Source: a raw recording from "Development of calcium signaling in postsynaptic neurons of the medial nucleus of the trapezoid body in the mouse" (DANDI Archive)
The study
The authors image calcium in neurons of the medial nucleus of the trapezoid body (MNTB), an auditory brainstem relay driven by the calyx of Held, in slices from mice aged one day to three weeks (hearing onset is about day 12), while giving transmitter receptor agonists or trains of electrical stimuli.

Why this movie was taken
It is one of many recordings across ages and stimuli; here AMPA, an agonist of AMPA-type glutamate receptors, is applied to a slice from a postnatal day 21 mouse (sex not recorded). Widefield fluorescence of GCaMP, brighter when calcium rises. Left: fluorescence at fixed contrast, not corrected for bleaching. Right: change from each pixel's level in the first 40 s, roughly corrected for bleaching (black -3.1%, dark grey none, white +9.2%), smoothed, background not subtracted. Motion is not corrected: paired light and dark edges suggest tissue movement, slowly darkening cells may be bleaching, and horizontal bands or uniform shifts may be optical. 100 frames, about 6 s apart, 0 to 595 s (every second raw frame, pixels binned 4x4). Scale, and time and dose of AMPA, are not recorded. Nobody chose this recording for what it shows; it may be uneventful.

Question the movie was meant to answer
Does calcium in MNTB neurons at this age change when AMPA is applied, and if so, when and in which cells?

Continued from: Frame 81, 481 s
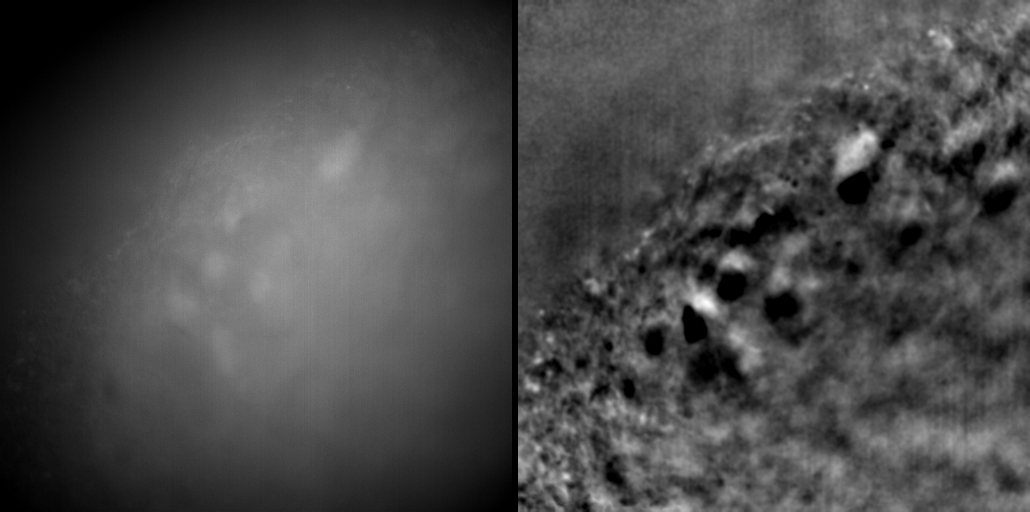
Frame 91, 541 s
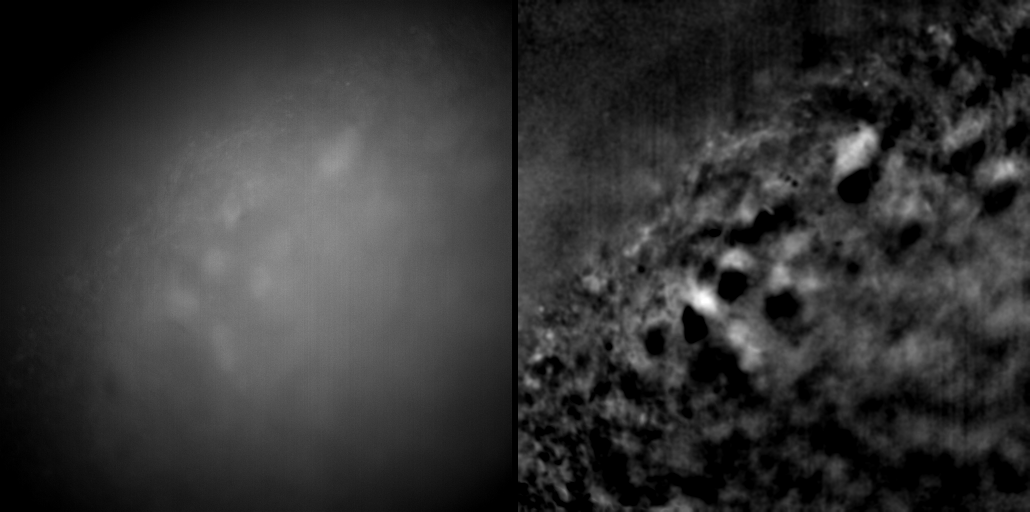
The principal neurons still show no calcium rise of their own while the slice goes on drifting toward its edge, by about a tenth of a soma diameter over this minute. The brightest soma, its round neighbour, the angular cell and the deeper neuron become fainter against nearby tissue, whereas a small soma closer to the edge gains a clear outline. Its gain is slow and comes as other cells blur, so it is moving into the focal plane rather than responding to AMPA. The light strip beside the elongated soma becomes slightly clearer, which fits the same slow movement.

Shared fluorescence changes follow optical bands rather than cells. The middle of the field falls from about 499 s to a low at 517-523 s, then mostly recovers by 535 s. At 541 s the top and bottom are dark instead, including the cell-free region beyond the slice edge, so neither neuronal inhibition nor calcium clearance is needed to explain it. The deeper neuron's dark side swells at 523 s and shrinks as the band lifts, which shared dimming explains; the part that remains reflects displacement, defocus and perhaps bleaching. A large, lasting somatic response to AMPA is still absent, but small ones could be hidden.

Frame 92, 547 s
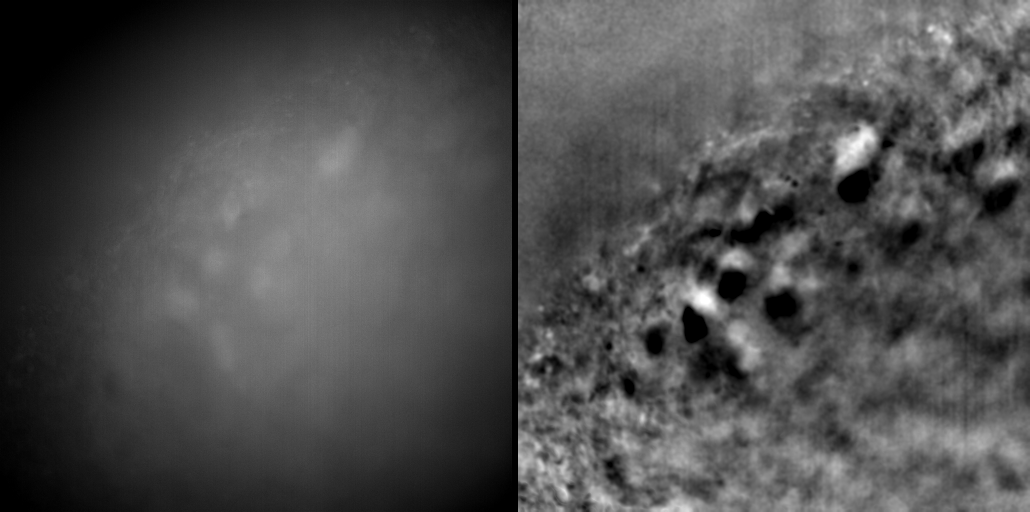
The principal neurons did not visibly change over these 6 s. The brightest soma, its round neighbour, the deeper neuron and the elongated soma keep their light and dark sides in the same places, so the slice holds its displaced position and no cell fills with a calcium increase.

The deep neuropil farthest from the slice edge brightens strongly, but so does the cell-free region at the top of the field, while tissue and cell-free region through the middle change less. That pattern is the lifting of the top and bottom bands seen at 541 s, not calcium entering neuropil. The deep tissue regains its mottled texture without any new rounded body, so no neuron there appears to have been strongly activated while it was masked. A large, lasting AMPA response remains absent this late in the recording, though small rises in displaced somata still cannot be excluded.

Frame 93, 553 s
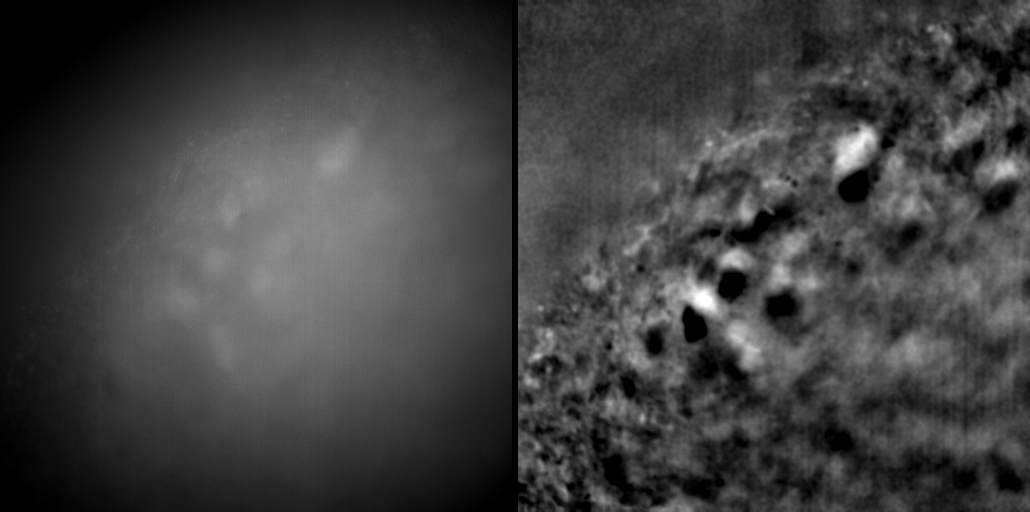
The principal neurons did not visibly change over these 6 s. The brightest soma, its round neighbour, the deeper neuron and the elongated soma keep their light and dark sides in the same places, so the slice stays displaced but nearly still, and no cell fills with a calcium increase.

The deep neuropil farthest from the slice edge loses the brightness it regained at 547 s, and the cell-free region at the top of the field dims with it, while tissue through the middle holds steady or lightens slightly. This is the top and bottom banding returning, not neuropil clearing calcium. A small patch in the deep tissue now looks black, but it was already faintly darker in the same place at 547 s, so the shared dimming explains it better than a fall in one cell's calcium. A large somatic response to AMPA is still absent through the middle of the field; small changes under the bands cannot be judged.

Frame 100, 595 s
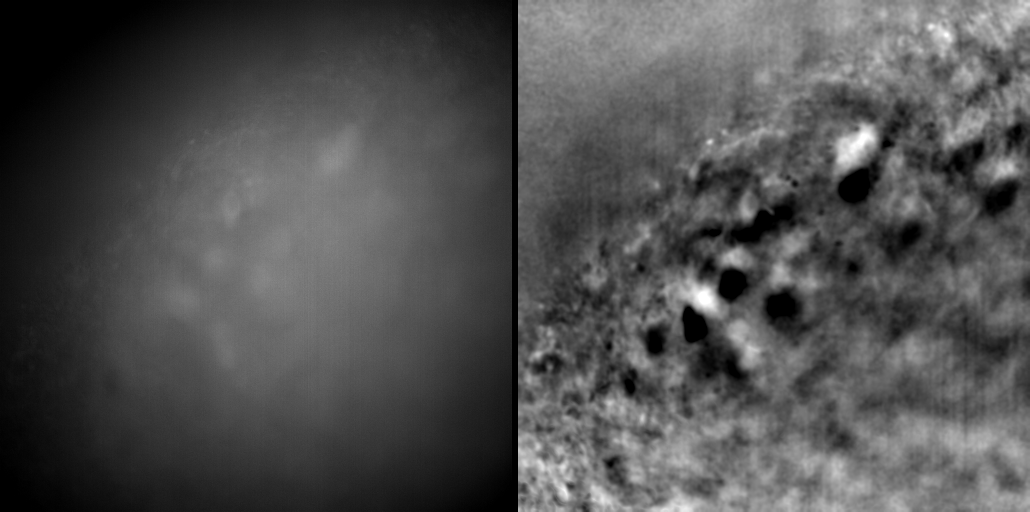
The principal neurons end the recording without a large or lasting calcium response. The slice continues to creep toward its edge, and the round, angular and deeper somata become fainter against the neuropil, so displacement, defocus and bleaching still shape what can be seen. No soma brightens as a whole.

Fluorescence falls to a low at 565-577 s, mostly at the top and bottom of the field, then jumps by 583 s and is high there at 595 s. The cell-free region beyond the slice edge follows the deep neuropil through both phases, and the middle changes less, so this is optical banding rather than a late neuropil response to AMPA. The black patch in deep tissue fades to a faint mark as the band lifts, which supports the earlier view that it was not a cell clearing calcium.

Across 595 s, the only convincing soma-confined rise is the brief one in the angular cell near 80 s. Mature receptor desensitisation, potassium currents or calcium buffering could keep the others low, as could ineffective AMPA delivery or unhealthy surface cells; small responses remain undetectable.

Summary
MNTB principal neurons normally fire when calyceal glutamate opens their AMPA receptors. Bath AMPA should depolarise them directly and admit calcium through voltage-gated channels or calcium-permeable receptors, unless desensitisation, potassium currents, buffering or extrusion limit the rise.

No soma produced a large, lasting calcium rise. The one likely cellular signal is a transient in the angular neuron: it brightens abruptly at 78 s, peaks at 84 s and fades over about a minute, while its neighbours stay level. The slice drifts toward its edge from the first frames, pauses from about 250 to 320 s, and then continues to the end, moving about one soma diameter in all. A brief focus change spans 186-198 s. From 385 s a faint round cell between the angular and elongated somata loses its fluorescence within about half a minute and does not recover. Dark patches mark where cells had been; light patches largely mark where they moved. The other fluctuations extended beyond the slice and were mostly optical.

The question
The movie answers this only partly. One neuron probably shows a modest calcium transient at 78-84 s, but without the application time it cannot be assigned to AMPA, and spontaneous activity or poor health remain possible. Following each recognisable soma as it moves, no other rises clearly against its surroundings apart from the focus change and a small soma drifting into focus. In a nearly still AMPA-treated slice from another day-21 mouse in the same dataset, many somata fill with fluorescence, one after another, from about three minutes onward. Neurons of this age can therefore brighten visibly in such recordings, and a response of that size in the main somata here should have been detected. Their silence is more likely particular to this slice (delivery, dose, depth, health) than a general maturity effect, but one comparison cannot settle it. Small or gradual rises could still be hidden by motion, defocus, bleaching and banding.

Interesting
1. Single-cell transient: the angular neuron's rise at 78 s is confined to its soma and absent from adjacent cells and texture. The brightening is certain; calcium is the likely cause, AMPA only a possible one. Record the application time, image faster, and repeat with vehicle and an AMPA-receptor blocker.

2. Loss of one cell's signal at 385-409 s: the faint round cell ends darker than its surroundings. The loss is certain. Leakage through a failing membrane is a guess, beside a calcium fall or movement in depth. A dead-cell dye and a calcium-insensitive fluorophore would separate these.

3. Tissue movement and fading contrast: most somata blur and lose contrast while the elongated soma and a small soma nearer the edge become clearer. Movement is highly certain. It starts with the recording, which argues against swelling triggered by AMPA arriving later. An electrically stimulated recording from the same mouse moved much less over about three minutes, so settling or solution flow peculiar to this recording is likelier. Image stacks with an inert marker, then ionomycin with calcium, would test whether the faded cells still respond.

